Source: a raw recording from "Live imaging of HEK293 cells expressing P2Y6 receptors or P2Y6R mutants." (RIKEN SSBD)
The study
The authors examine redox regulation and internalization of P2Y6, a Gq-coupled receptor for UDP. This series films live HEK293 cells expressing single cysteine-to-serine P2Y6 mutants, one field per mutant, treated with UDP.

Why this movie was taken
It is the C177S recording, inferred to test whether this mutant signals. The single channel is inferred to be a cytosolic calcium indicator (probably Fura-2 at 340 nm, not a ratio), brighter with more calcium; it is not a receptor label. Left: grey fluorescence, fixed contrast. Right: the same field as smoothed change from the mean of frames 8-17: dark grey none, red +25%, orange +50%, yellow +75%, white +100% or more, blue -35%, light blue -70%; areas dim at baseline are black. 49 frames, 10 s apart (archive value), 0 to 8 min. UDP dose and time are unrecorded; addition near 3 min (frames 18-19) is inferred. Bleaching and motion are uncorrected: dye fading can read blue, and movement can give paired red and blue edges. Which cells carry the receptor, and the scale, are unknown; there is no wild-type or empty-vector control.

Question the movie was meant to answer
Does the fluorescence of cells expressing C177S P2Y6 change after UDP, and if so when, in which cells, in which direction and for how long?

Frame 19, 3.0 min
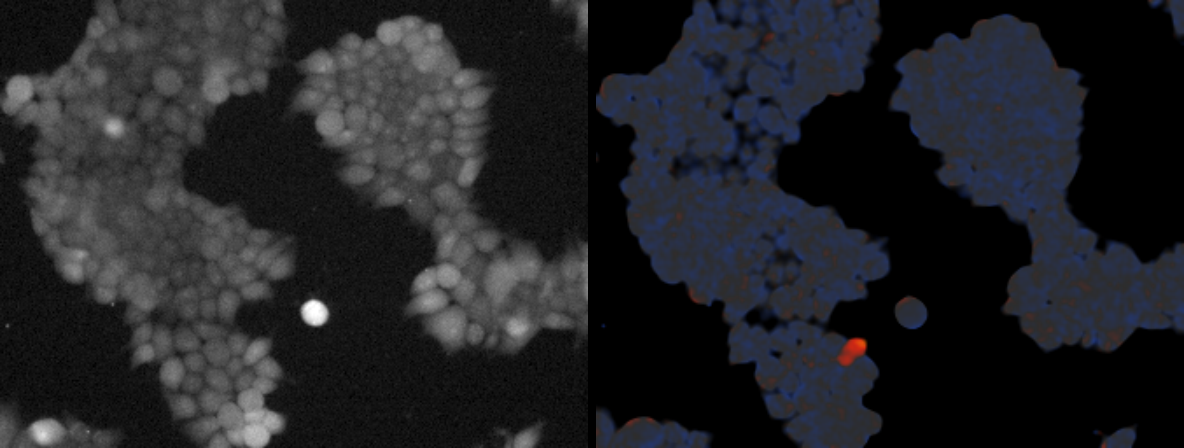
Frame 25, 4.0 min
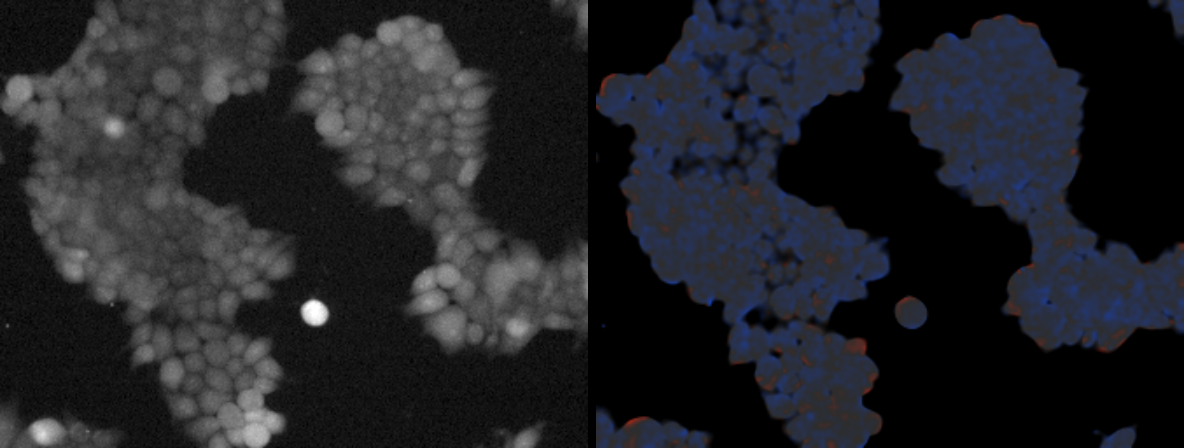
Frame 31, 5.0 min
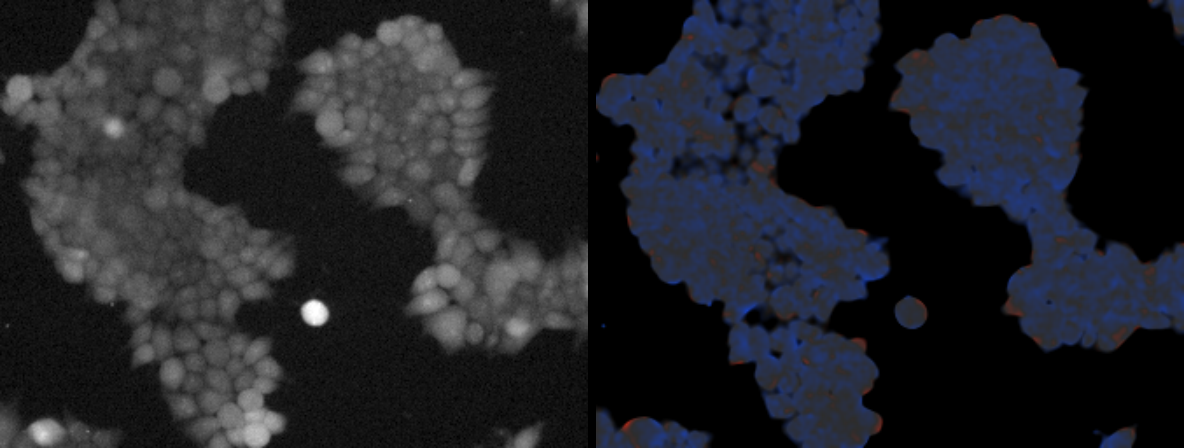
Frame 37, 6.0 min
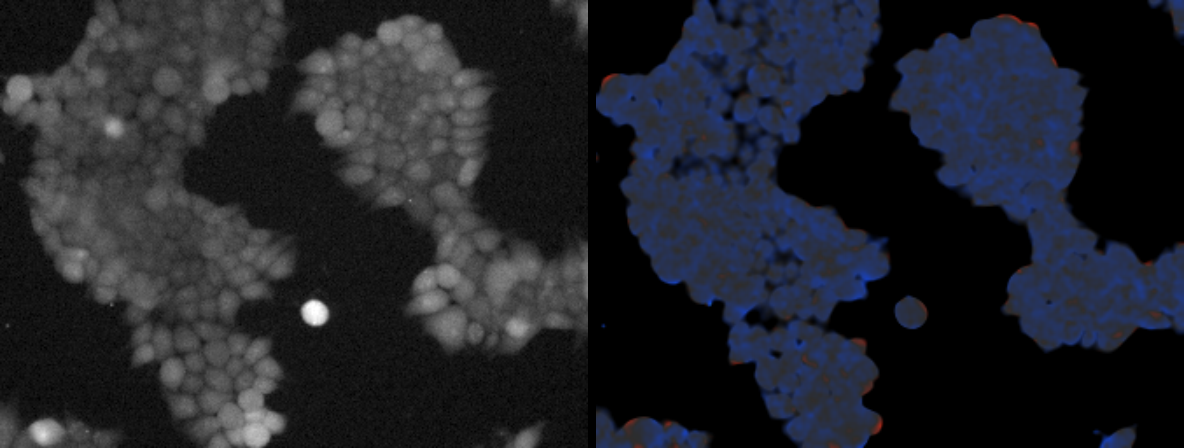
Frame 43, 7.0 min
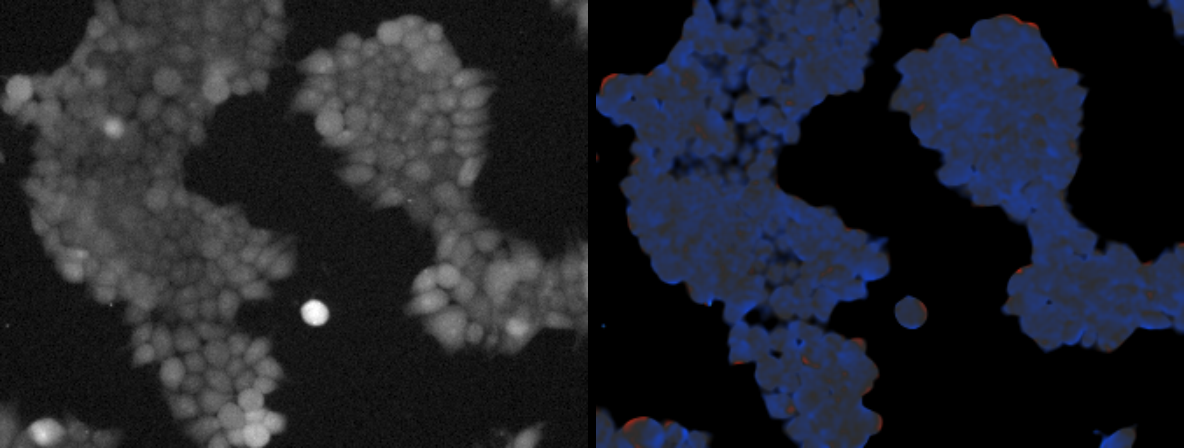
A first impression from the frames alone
C177S cells show no general calcium rise, so the field may serve as an accidental negative control for the sibling mutants. No island responds from 3.0 to 8.0 min, although the notes report that four sibling mutants brighten at once over 22-39% of their cell area. HEK293 cells have native P2Y receptors that sense ATP or UTP. If this field received the same solution, silence suggests that neither UTP contamination of the UDP nor ATP released by the addition is enough to drive them. The sibling responses would then come from the transfected receptor. It also fits Cys177 being needed through its likely extracellular disulfide. Both readings depend on these cells being competent and the UDP active.

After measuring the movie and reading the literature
C177S P2Y6 cells ignore UDP; siblings respond
In this one recording, no C177S P2Y6 cell began to brighten when UDP was apparently added, although the same measurement found strong responses in all four sister-mutant recordings; this fits a non-working receptor, but failed transfection, inactive UDP or unresponsive cells were not tested.

The cause of the silence is untested: there is no surface-expression measure, UDP-activity check, ATP challenge, vector control or second C177S field.

What is seen is clear. P2Y6 couples UDP to a calcium rise, and in four sibling movies a mosaic of cells brightens in a single frame, frame 19: 21/49, 16/33, 11/72 and 41/105 regions exceed +10%. In C177S, 0 of 119 regions begin a rise then. The field fades steadily, with a step of -0.22 +/- 0.08%. One cell in the bottom island brightens by about 20%, but from frames 15-16, before the inferred addition, and recovers by about frame 28; it is better read as spontaneous.

The null result has a limit. Responses planted in the C177S tiles are recovered 96% of the time at +8%, but only 33% at +5%. Sibling tiles of matching brightness respond in 30-58% of cases, and the contrast survives with or without background subtraction, so dye level, 8-bit export and processing do not create it. These files are single-wavelength exports, so absolute calcium is unknown.

Was anything added? The empty background drops at frame 19 in 5 of 5 files, the largest step in each, and the C177S image jolts for one frame at frame 18. Added liquid is the likely cause (inference). It does not show that the liquid held active UDP. The same drop explains why the display turns blue at frame 19: uncorrected C177S cells dim 2.0%, and silent sibling cells dim as well.

The likeliest reading, about 65%, is a non-functional receptor. Cys177 is presumed to bond loop 2 to helix 3. In other receptors, losing that bond impairs binding, signalling or delivery to different degrees, so total silence is plausible but not forced. The movie cannot separate no expression, no delivery, no binding and no coupling, and a failed transfection looks identical.

The negative-control idea is conditional and largely redundant. Siblings already contain silent cells in dishes where the solution evidently worked: tiles 14 px or more from a responder average -0.3 to +0.8%. A few distant tiles step +1.3 to +1.5%, but the sign depends on background subtraction, so a very small native response is not excluded. A published P2Y6 study in HeLa holds the missing control: a dead mutant ignored its agonist while ATP still worked.

The record names this as the figure S5 series; the paper was unreadable and probably plots this trace. One unreplicated field with an unsurprising result merits a low score.

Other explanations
1. Transfection failed in this dish (about 15%). For: no responder; no receptor label. Against: nothing direct.
2. UDP absent, inactive, or vehicle only (about 9%). For: addition unrecorded. Against: the background drop and jolt show handling, but not what was added; the C177S drop (-1.3) is smaller than in three siblings (-2.0 to -3.2) though larger than in C119S (-0.6), so a smaller volume cannot be excluded.
3. Cells unable to respond (about 6%). For: field is denser (mask 45% vs 16-37%). Against: one cell made a transient; a large C148S island has 39% responding tiles; baseline brightness similar. One cell does not show that the field is competent.
4. Weak or late rise missed (about 4%). A +5% rise would be found in only 33% of tiles. Late deviation from the fade line is +0.41%, which a curved bleaching line could give.
5. Export or processing artefact (about 1%). Against: same export and code find responders in 4 of 4 siblings, with or without background subtraction.

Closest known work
Nearest opened: PMC10419011 (passages), conserved helix 3-loop 2 cysteines mutated in peptide GPCRs. Same: signalling impaired (Y2 loses detectable binding, MOR mutants largely intracellular). Differs: other receptors; most reach the membrane and keep some G-protein signalling. Left as new: only that P2Y6 C177S is silent in one field.
PMC13486327 (passages opened): OR51E2 C4S and C168S lose surface expression and agonist response in HEK293T. Differs: receptor, and an N-terminal disulfide.
PMC11817550 (passages opened): P2Y6 AAY mutant in HeLa loses the 3-phenacyl-UDP response but keeps the ATP response through other P2Y receptors, by Fura-2. Same: dead P2Y6 mutant in calcium imaging, with the ATP control missing here. Differs: cell line, mutation, agonist.
PMC11352859 (passages opened): MRS2578 binds covalently to an intracellular P2Y6 cysteine; nothing on Cys177.
PMC6298923, PMC7031529: seen in search only, not opened.
No readable paper testing P2Y6 C177S was found.

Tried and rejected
Frame 18 red/blue edges as signal: a 0.3 display-px one-frame shift. The blue turn at frame 19 as a calcium fall: the uncorrected median drops 2.0%, but silent sibling cells drop too (0.8-1.6%) and it is nearly gone (-0.2%) after background subtraction, so an additive image-wide drop. The one bright cell as a UDP response: starts at frames 15-16.
Measurements against or unexplained: silent sibling tiles 40 px or more from a responder step +1.3% (C220S, n=34) and +1.5% (C159S, n=8), but turn to -0.6% and +0.3% without background subtraction, so a small native response there is neither shown nor excluded. The C177S residual step of -0.22% is formally 2.8 SE. With a looser mask 3/586 tiles pass +5% at frame 19, and 3/586 pass a 10% three-frame test later (1/546 with the standard mask). Segmentation is coarse, so region counts are not exact cell counts. A check stopped on a print error before the injection test, rerun as a check.

